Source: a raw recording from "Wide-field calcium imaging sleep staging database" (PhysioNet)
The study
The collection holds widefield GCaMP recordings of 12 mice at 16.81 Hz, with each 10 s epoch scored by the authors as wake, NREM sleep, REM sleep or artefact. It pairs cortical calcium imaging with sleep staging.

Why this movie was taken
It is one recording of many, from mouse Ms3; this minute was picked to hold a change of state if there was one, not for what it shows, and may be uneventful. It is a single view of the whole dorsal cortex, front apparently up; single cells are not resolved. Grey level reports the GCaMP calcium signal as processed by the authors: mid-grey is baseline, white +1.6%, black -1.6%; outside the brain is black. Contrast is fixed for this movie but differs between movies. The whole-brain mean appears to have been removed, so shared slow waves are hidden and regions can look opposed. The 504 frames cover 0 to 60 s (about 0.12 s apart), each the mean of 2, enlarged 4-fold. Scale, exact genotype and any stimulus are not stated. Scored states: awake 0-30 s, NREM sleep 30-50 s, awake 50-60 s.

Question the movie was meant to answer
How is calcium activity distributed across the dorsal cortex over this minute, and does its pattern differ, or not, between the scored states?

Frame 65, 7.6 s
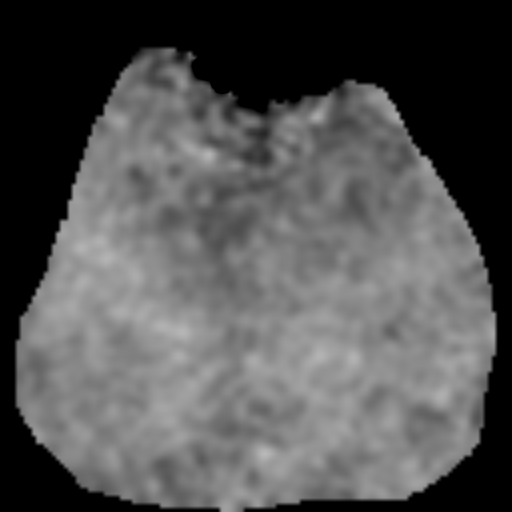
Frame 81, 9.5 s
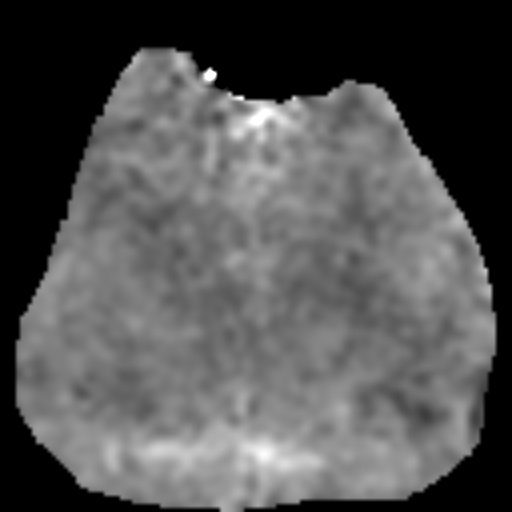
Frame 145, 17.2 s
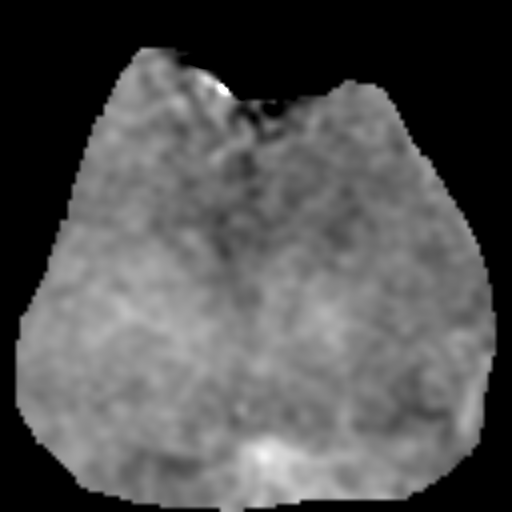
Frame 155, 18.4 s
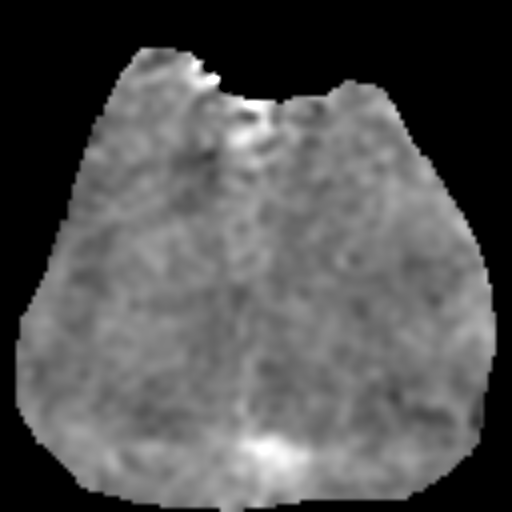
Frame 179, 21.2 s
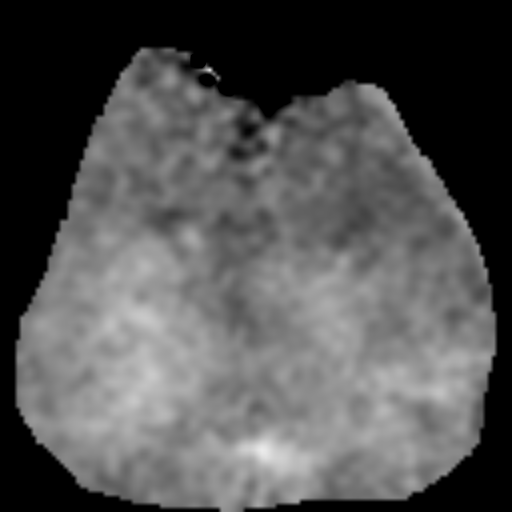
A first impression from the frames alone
The recurring front-to-back contrast looks like a two-stage sequence, not one pattern that rises and fades. Seen: several episodes start with a diffuse low that includes the frontal pole while posterior cortex is broadly raised (7.6, 21.2, 35.1, 49.6, 57.0 s). About 1-1.5 s later the most anterior cortex has mostly recovered, and the low has condensed into a band over probable caudal motor cortex. The posterior rise has by then narrowed toward medial somatosensory cortex, with parietal or visual areas often sinking (8.5, 22.2, 36.7, about 50.7, 58.1 s). The 17.2 s episode shows stage one but only a weak second stage. The order appears in wake and NREM. Stage two has sharper, more vessel-like texture. Inference: stage one may be a neuronal calcium event and stage two partly its delayed, imperfectly corrected haemodynamic echo. Alternatively, frontal, motor and parietal neurons may change activity in a fixed order. The notes describe pieces of this but treat the contrast as one pattern.

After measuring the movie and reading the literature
Front-to-back contrast evolves in two ordered steps
In two of three recordings of one mouse, a smooth front-dark, back-bright pattern turned within about a second into a sharper, patchier one (11 of 12 events), with veins going from darker to brighter across most events, so the later step may be partly blood signal, though this could not be tested directly.

The deciding test is missing: without reflectance, uncorrected fluorescence or the brain-wide mean, the cause of the second stage cannot be settled.

What is seen is an order. In mouse Ms3, posterior cortex brightens smoothly while the front is relatively dark. Within about a second the low becomes a band over probable caudal motor cortex, medial somatosensory cortex stays raised, and visual or parietal cortex falls, mainly on the right. Caudal motor cortex deepened in 8/8 events on the left and 7/8 on the right; right visual cortex fell in 8/8; the front recovered in 8/8 on the left but 5/8 on the right. Seven of eight events were in order. The exception contains two cycles back to back.

Counts alone do not exceed chance (about 0.6 per event), and whole-map lags are not significant. The stronger support comes from carrying the main-movie templates unchanged into Ms3_fc8: 4/4 in order, 0.95 s, p 0.007. All-wake Ms3_fc12 failed (4/6, p 0.66). The order was not testable in the other three mice, so nothing is claimed beyond one mouse.

Processing could matter. Averaging two frames (0.12 s) is too short to make a 0.8 s lag. A simulated single pattern with its mean removed produced no order. But mean removal makes every low relative and can invent opposition between regions.

Is stage two blood? The fine texture is a fixed mosaic shared between recordings (r 0.94), and lags stage one by 0.71-0.83 s when taken from the other recording (p 0.006 and 0.022). It sharpened relative to the smooth signal in 6/8 events here and 4/4 in fc8. The frontal sinus peaks after the contrast in all 12. These fit delays of 0.6-1.5 s from the nearest opened paper, PMC5648115.

Against this, the veins are biphasic: already dark a second before the contrast peak and bright afterwards. Indicator-free tissue would do the same if the hidden brain-wide calcium mean rose and fell. Vein swings also occur in fc12 without the order. Stage two mostly keeps the sign of stage one, and its mosaic is not vessel-shaped. I therefore lower the blood account to about 0.5, with a neuronal sequence at about 0.25 and slow displacement at about 0.15.

What is left as new is small: a two-step description of one mouse's contrast events, with known ingredients. The later step should be checked against reflectance before being read as neuronal.

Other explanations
1) Ordered neuronal sequence, about 0.25. For: stage two is largely same-sign as stage one and begins within about 0.4-0.5 s (frames 417-421); sides differ. Against: fixed fine mosaic, slow time course. Untested: needs a haemodynamics-free signal.
2) Slow tissue displacement with movement or arousal, about 0.15. For: some dipole-like pairs, edge flashes at 23.4 s. Against: one sign, 1-2 s long; fc12's movement-like leading pattern differs (r -0.06). Untested: no raw image or behaviour.
3) Mean removal. A simulated single pattern plus noise, with the per-frame mean removed, gave both components at zero lag and asymmetry 0.00, so it does not by itself create the order. It can create opposed signs, and can make veins look dark then bright.
4) Static vessel shadows, under 0.05: texture would be simultaneous with the smooth rise.
5) Noise or selection of frames, under 0.05 for these two Ms3 recordings.

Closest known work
Nearest opened: PMC5648115 (passages), Washington University GCaMP6 plus haemoglobin in awake and anaesthetised mice; correction for haemoglobin, global signal regressed, calcium-to-haemoglobin lag 0.65 s evoked and 0.6-1.5 s. Same: method family and lag. Left as new: a two-step antero-posterior contrast with fixed fine texture in one mouse; not in the passages read.
PMC5003860 (passages): haemodynamic cross-talk in widefield fluorescence, approximate correction, sharp surface-vessel patterns. Same: proposed mechanism. Differs: no such sequence in passages read.
PMC10592480 (passages): awake mice; anterior lateral frontal and posterior cortex decouple at low arousal; HbT follows neural events. Differs: correlation states, not this order.
PMC12119086 (passages): haemodynamic occlusion in GFP mice, sagittal sinus suspected. Differs: mainly two-photon.
PMC9653484 (passages): sleep/wake imaging with global signal removal; antero-posterior organisation. Differs: no such sequence in passages read.
PMC6284571 (passages): ordered coactivations within global calcium waves; supports the neuronal rival.
PMC7758068 (not opened, search abstract only): large blood-volume changes in NREM.

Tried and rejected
Whole-map lag and raw regional lag: not significant. Peak counts alone: not significant. An earlier vein result (tree 1.43 s after the fine pattern, r 0.62) is narrowed: the sign of such components is arbitrary, and in fc8 the strongest link was negative at -1.07 s. A check's tree rows also had unfixed sign. After fixing the sign once from the fc8 sinus (that anchor is weak, r 0.15) the tree is dark before and bright after. 'Veins follow' is therefore not clean proof of blood. Posterior midline to row 75 does not follow the frontal sinus (r 0.03). Lagged maps in other mice were display-saturated in Ms3 and Ms5 and judged by eye only; not used as evidence. Movement, blood signal and the global mean could not be measured.

